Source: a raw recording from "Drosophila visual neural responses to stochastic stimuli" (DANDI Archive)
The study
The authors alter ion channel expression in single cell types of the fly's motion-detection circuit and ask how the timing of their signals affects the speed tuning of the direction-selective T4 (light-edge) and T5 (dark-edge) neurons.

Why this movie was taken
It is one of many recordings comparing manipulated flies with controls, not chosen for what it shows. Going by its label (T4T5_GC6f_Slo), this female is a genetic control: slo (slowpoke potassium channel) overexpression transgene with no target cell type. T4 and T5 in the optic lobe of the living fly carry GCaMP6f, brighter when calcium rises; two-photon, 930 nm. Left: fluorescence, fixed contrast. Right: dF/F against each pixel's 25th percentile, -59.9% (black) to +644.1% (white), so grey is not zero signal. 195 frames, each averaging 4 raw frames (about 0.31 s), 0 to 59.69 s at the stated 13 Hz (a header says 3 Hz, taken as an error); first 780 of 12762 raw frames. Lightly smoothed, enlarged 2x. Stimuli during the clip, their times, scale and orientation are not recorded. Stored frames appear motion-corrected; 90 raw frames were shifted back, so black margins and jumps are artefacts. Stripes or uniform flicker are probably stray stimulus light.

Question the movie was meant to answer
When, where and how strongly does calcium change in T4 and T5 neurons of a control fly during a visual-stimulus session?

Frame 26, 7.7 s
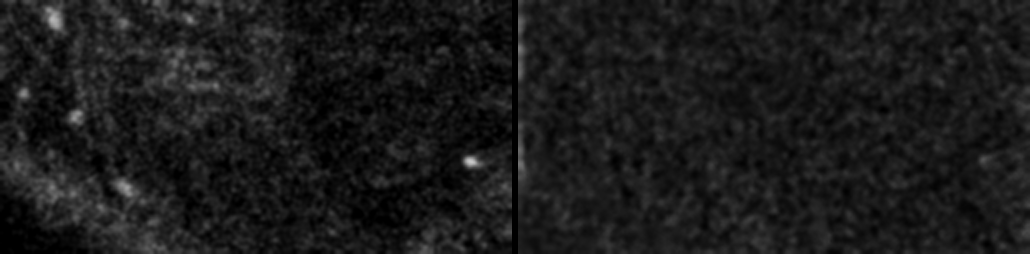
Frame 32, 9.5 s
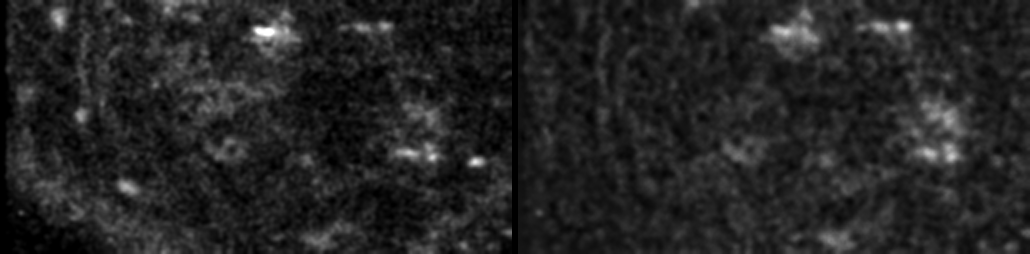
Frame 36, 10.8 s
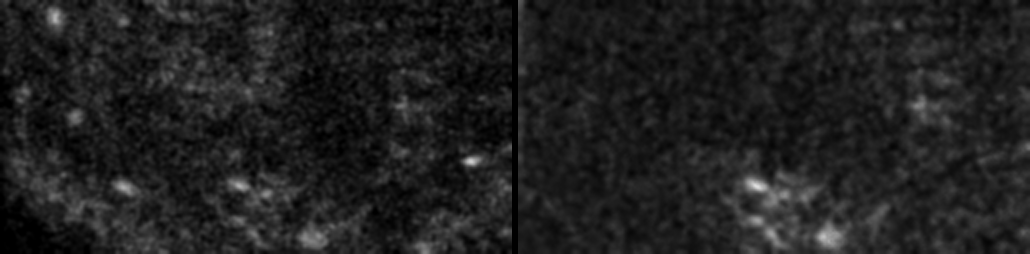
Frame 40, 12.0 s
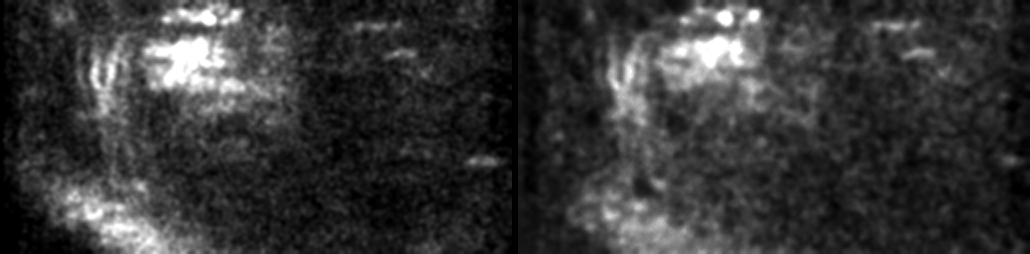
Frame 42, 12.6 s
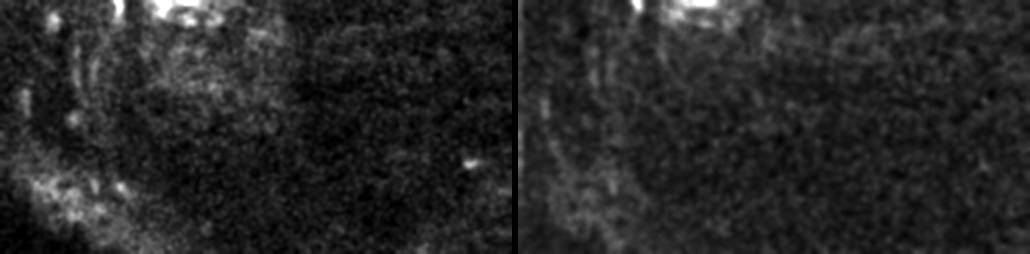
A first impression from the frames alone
Compact profiles brighten in opposition, suggesting in-and-out-of-focus movement that the sideways checks miss. Seen: when the middle profile is brighter, the isolated profile and the one beside the edge band tend to be dimmer (4.9, 49.2, 52.0, 54.5, 57.8 s). The reverse holds at 20.3, 37.2 and 52.6 s. The state flips between 3.4 and 4.9 s and between 52.0 and 52.6 s, without much sideways displacement. Inference: the profiles probably lie at slightly different depths, so an axial movement of the brain brightens one set while dimming the other. The slow fade of the middle profile in the first 8 s, read in the notes as possible calcium settling, may be partly this. The notes used sideways position as the main control, so a free depth readout would matter for every weak event. Truly opposed calcium in different neurites is the less likely alternative.

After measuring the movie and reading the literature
Focus wobble makes bright fly-neuron spots alternate
In this fly-brain movie four of five steady bright spots brighten and dim in two opposed pairs while the tissue distorts in step with them, which is best explained by tissue moving in and out of focus and not by nerve activity.

First, the limit. No z-stack, red channel, body camera or raw frames exist here, so axial movement is inferred; what is measured is brightness and sideways geometry.

The T4/T5 recording contains compact profiles that stay bright while the field is quiet, probably neurites crossing the plane (identity inferred). Four of the five tracked form two opposed pairs: all four cross pairs are negative in 117 quiet frames (-0.52 to -0.64), both within-pair values positive (0.77, 0.80). The fifth joins the middle profile but opposes neither of the others. Of the 25 largest steps of the middle profile, the isolated one moved oppositely in 22, as did the one by the edge band. The pattern survives removal of slow trends, saturated frames and margin frames. At 52 s the pattern swaps for one 0.31 s frame and swaps back.

Movement is favoured over calcium because geometry changes too. Taking brightness only from other profiles, the distance between a spot-free neuropil patch and the isolated profile follows it at r -0.85 (fast -0.65; null about +/-0.18). Seven of seven distances across the field follow; the one within a pair does not. Diffuse tissue also takes part: a neuropil patch dims and the edge band brightens by about 15%, in a patchwork and not a smooth gradient. The signed swings show no link to stimulus-driven activity. Against this, spot width barely changes, one neurite patch shows no fast link, and the displacement is almost wholly along one image axis, so stretch or tilt may accompany pure focus change.

The slow fade of the middle profile in the first 8 s is mostly something else: depth predicts about 30% of it. Bleaching and calcium settling cannot be told apart.

Two of five other movies repeat the effect weakly, each with one opposed pair and with matching separation of spot-free patches. One is borderline and two, poor in isolated profiles, show nothing.

Averaging four raw frames and shifting some back can blur spots, but should dim them together; it is unlikely to create opposed pairs, and margin frames are not needed.

In practice, in this movie four small profiles change about 1.5- to 2-fold and two diffuse areas about 15% without evident activity. Weak events in such profiles should not be read as calcium without a depth check; the large bursts are not addressed here.

Focus motion altering small structures is known in mice (PMC7318612). The source paper could not be opened. This is an ordinary imaging artefact, correctly spotted.

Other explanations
1. Opposed calcium in different neurites: about 3%. For: the cells carry GCaMP. Against: linked stretching of the field, diffuse bands joining in, opposite full swings within one averaged frame, no link of the signed proxy to activity (-0.06; lag correlations -0.15 to 0.13). Not excluded for a minor part of the variance.
2. Registration, shift-back or 4-frame averaging: about 3%. The movie is a 780-frame excerpt averaged by 4, so a misaligned raw frame can blur a spot. Against: frames with margins removed (110 of 117 kept) and a wider aperture leave the result; blur should dim all profiles together, not brighten two and dim two. Raw 13 Hz frames could not be tested, and small misalignment within an average remains possible. Averaging can only hide faster motion.
3. Illumination or gain gradient across rows: about 1%. Against: spot-free upper and lower background vary about 4% and do not follow the proxy (-0.04, 0.15); opposite signs sit side by side.
4. Saturation, noise or selection by eye: under 1%.
Separate claim, initial fade of B: only partly depth. A fit on later frames predicts 79 to 58 where B went 152 to 81, about 30% of the fall; with C and D matched, B is 152 early and 76 late. Adding a shared slow fade cuts early error from 0.21 to 0.13 but leaves A misfitted (+0.11). Bleaching, calcium settling and a second motion mode cannot be separated.

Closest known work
Nearest, PMC7318612 (opened by passages): z-motion in awake mice makes ROIs change intensity as they go in or out of focus, worst for sub-micron boutons; corrected with a reference volume and anatomical marker. Same: the mechanism, and small profiles hit hardest. Differs: mouse cortex, an anatomical channel; no opposed-sign readout in the passages read. Left as new: only this fly instance, and the opposed sign used as a clue without a second channel.
PMC9518861 (opened by passages): motion makes false fluorescence changes, corrected with an activity-independent channel. Same: the artefact class. Differs: two channels, C. elegans example.
PMC12214772 (abstract only): translation, rotation and deformation of the brain confound fluorescence in a freely moving animal.
No fly optic-lobe report of this pattern was found in 7 searches, which do not cover closed papers.

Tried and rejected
Saturation, noise, row gain, margin frames, aperture size and slow drift as the only cause: tested, do not remove the effect. Spot width as a focus measure: uninformative. Depth as full cause of the first 8 s fade: rejected. Link of the signed proxy to stimulus-driven activity: none found; |proxy| weakly follows the activity index (0.27). Not possible: z-stack, red channel, body images, raw 13 Hz frames.

